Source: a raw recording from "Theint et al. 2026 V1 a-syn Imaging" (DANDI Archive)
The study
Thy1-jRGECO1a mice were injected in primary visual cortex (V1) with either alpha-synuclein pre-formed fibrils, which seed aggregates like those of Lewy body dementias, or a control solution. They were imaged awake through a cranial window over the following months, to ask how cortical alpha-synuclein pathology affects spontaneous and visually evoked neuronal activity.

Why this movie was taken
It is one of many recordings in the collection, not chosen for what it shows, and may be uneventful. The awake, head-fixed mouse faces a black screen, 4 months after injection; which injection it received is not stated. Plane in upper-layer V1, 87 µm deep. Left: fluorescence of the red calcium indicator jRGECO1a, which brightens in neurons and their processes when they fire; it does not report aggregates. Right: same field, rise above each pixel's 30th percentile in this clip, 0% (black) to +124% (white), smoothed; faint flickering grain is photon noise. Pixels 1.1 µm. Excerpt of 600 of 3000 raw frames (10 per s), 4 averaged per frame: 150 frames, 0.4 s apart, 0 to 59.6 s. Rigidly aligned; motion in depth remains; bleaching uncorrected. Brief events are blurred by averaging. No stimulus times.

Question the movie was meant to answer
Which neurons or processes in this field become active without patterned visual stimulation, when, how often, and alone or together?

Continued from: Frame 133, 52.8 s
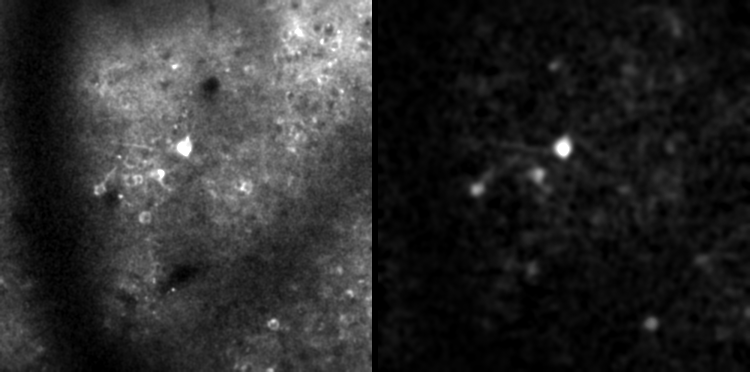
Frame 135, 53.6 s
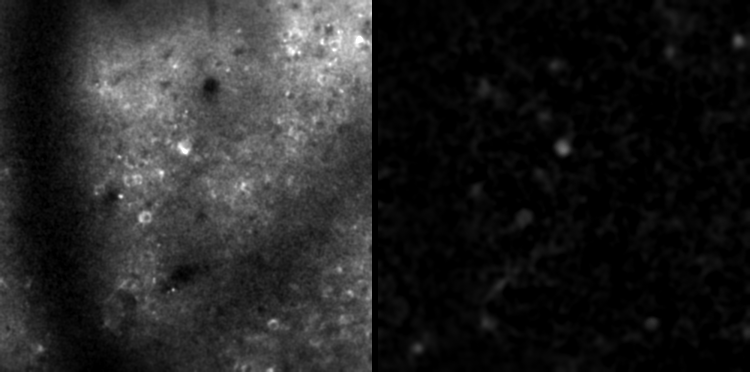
V1 winds this cluster episode down, and its leading neuron seems to lose the signal in its process before its soma. The soma between the cluster and the compact vessel is still near the top of the scale at 53.2 s, when its thin process has lost about two thirds of its signal, then falls by more than half by 53.6 s. That order fits a dendrite's larger membrane area for its volume. However, the soma's peak is clipped by the display, and a weak process also drops into the noise sooner, so the lag is only suggestive.

The soma beside the cluster and the outlying soma fall by more than half by 53.2 s, as a small body beyond the compact vessel and the lower-edge soma reach brief peaks. Both then dim, the latter with its ring still in view, so its firing has probably eased.

By 53.6 s only weak newcomers appear: a cell at the field edge in the denser region, bodies toward the lower edge and a faint oblique process beside the lower vessel, probably a dendrite. The soma below the cluster rises only slightly.

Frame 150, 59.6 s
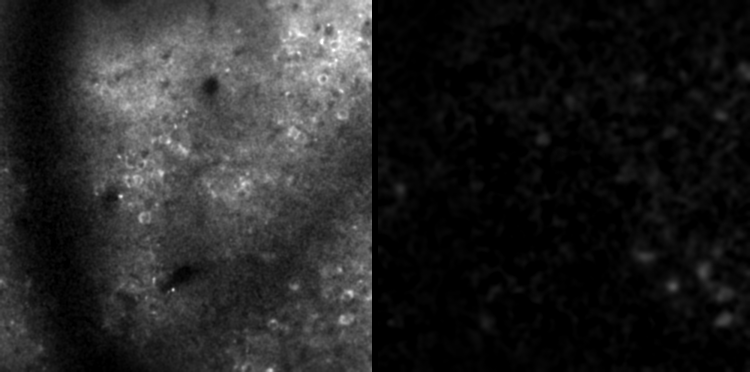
V1 ends the clip as it began, with strong bursts passing between a few neurons over quiet tissue. The lower-edge soma is bright at 54.0 to 54.4 s, dark by 55.6 s and up again at 58.4 s, when the rest of the field is nearly silent. The elongated soma farther along that edge, also bright at 38.0 s, tops the scale at 55.6 s and is gone by 56.8 s, fitting one strong burst.

At 56.4 s the soma just below the cluster jumps from near baseline to almost the top of the scale and is down to a third 0.4 s later, its first strong burst in nearly 20 s. The cell with the long thin process, first seen at 3.2 s, lights with it and stays raised to 58.0 s, so its dendrite and body probably received several spikes. The soma between the cluster and the compact vessel is moderately raised at 57.6 s. All are near baseline at 58.4 s.

At 59.6 s only weak rises remain near the lower edge, little above noise. Over the minute a few neurons fired repeatedly, mostly with staggered peaks.

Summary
Upper-layer V1 neurons remain active without patterned input. Recurrent, thalamic and arousal-related drive is known to make such cells spike; calcium then enters, brightens jRGECO1a and is pumped out, so repeated firing keeps a soma bright beyond about a second. Here activity was sparse and passed between a few neurons over mostly quiet neuropil. One soma, between the vessel-side cluster and the compact vessel, led the minute: it rose about 17 times, strongest at 11.6, 17.2, 21.6, 33.6, 37.2–38.0 and 52.8 s. The lower-edge soma rose about 13 times, strongest at 9.6, 26.8, 35.6, 38.4 and 42.0–44.0 s, and the soma just below the cluster fired near 7, 15, 22, 28, 35–37 and 56 s. Scattered groups of roughly five to ten bodies formed around 11–14, 21, 26, 35.6, 37–38, 40.4 and 43.6 s, with near-silence at about 5, 6, 20, 24 and 40 s. Processes lit with some somata, probably dendrites carrying back-propagated spikes. Vessels, dark nuclei and resting rings kept their contrast to within about 10%, so a shift in depth did not create these groups.

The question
Largely yes for which and when. The strong events sit in recognisable somata: the soma between cluster and compact vessel, the lower-edge soma, the soma below the cluster, and the gap-side soma (0.0 and 45.6 s). Most other bodies were active one to six times. Lit processes were clearest at 3.2, 7.6, 13.6, 43.6 and 52.8 s. Together or alone is only partly answered. Neurons overlapped within a second or so with peaks usually staggered, and no field-wide volley appeared. When the timing of each body was shuffled, all 53 bodies together were more co-active than chance, but 22 to 33 well-separated ones were not once the 37–38 s group was left out, so near neighbours sharing signal explain part of it. Exact rates and single spikes cannot be read, and nothing here identifies the injection or its effect.

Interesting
1. The lower-edge soma held a near-maximal signal from 42.0 to 44.0 s, although in this clip a burst typically kept only about 57% of its signal after 0.4 s and 22% after 0.8 s. Sustained spiking is likely (fairly confident); the display ceiling hides any variation at the top. Electrical recording with calcium imaging would settle it.

2. Processes lost signal sooner than their somata at 44.0 and 53.2 s, but at 14.0 s a dendrite and its unclipped soma fell by similar fractions. Faster dendritic clearance is possible (low confidence), since the bright somata are clipped at their peaks. Faster imaging of one traced cell, comparing normalised decays, would test it.

3. Diffuse neuropil rose by about 5–8% with most groups and stayed at 2% or less in quiet periods (correlation with the number of active bodies 0.6). This may be shared input to dendrites and axons, perhaps with arousal, or partly light spreading from active cells (moderate to low confidence). In darkness only about 28% of V1 excitatory cells responded to running in one study (PMC5030095), so pupil and running records with a calcium-independent label would be needed.

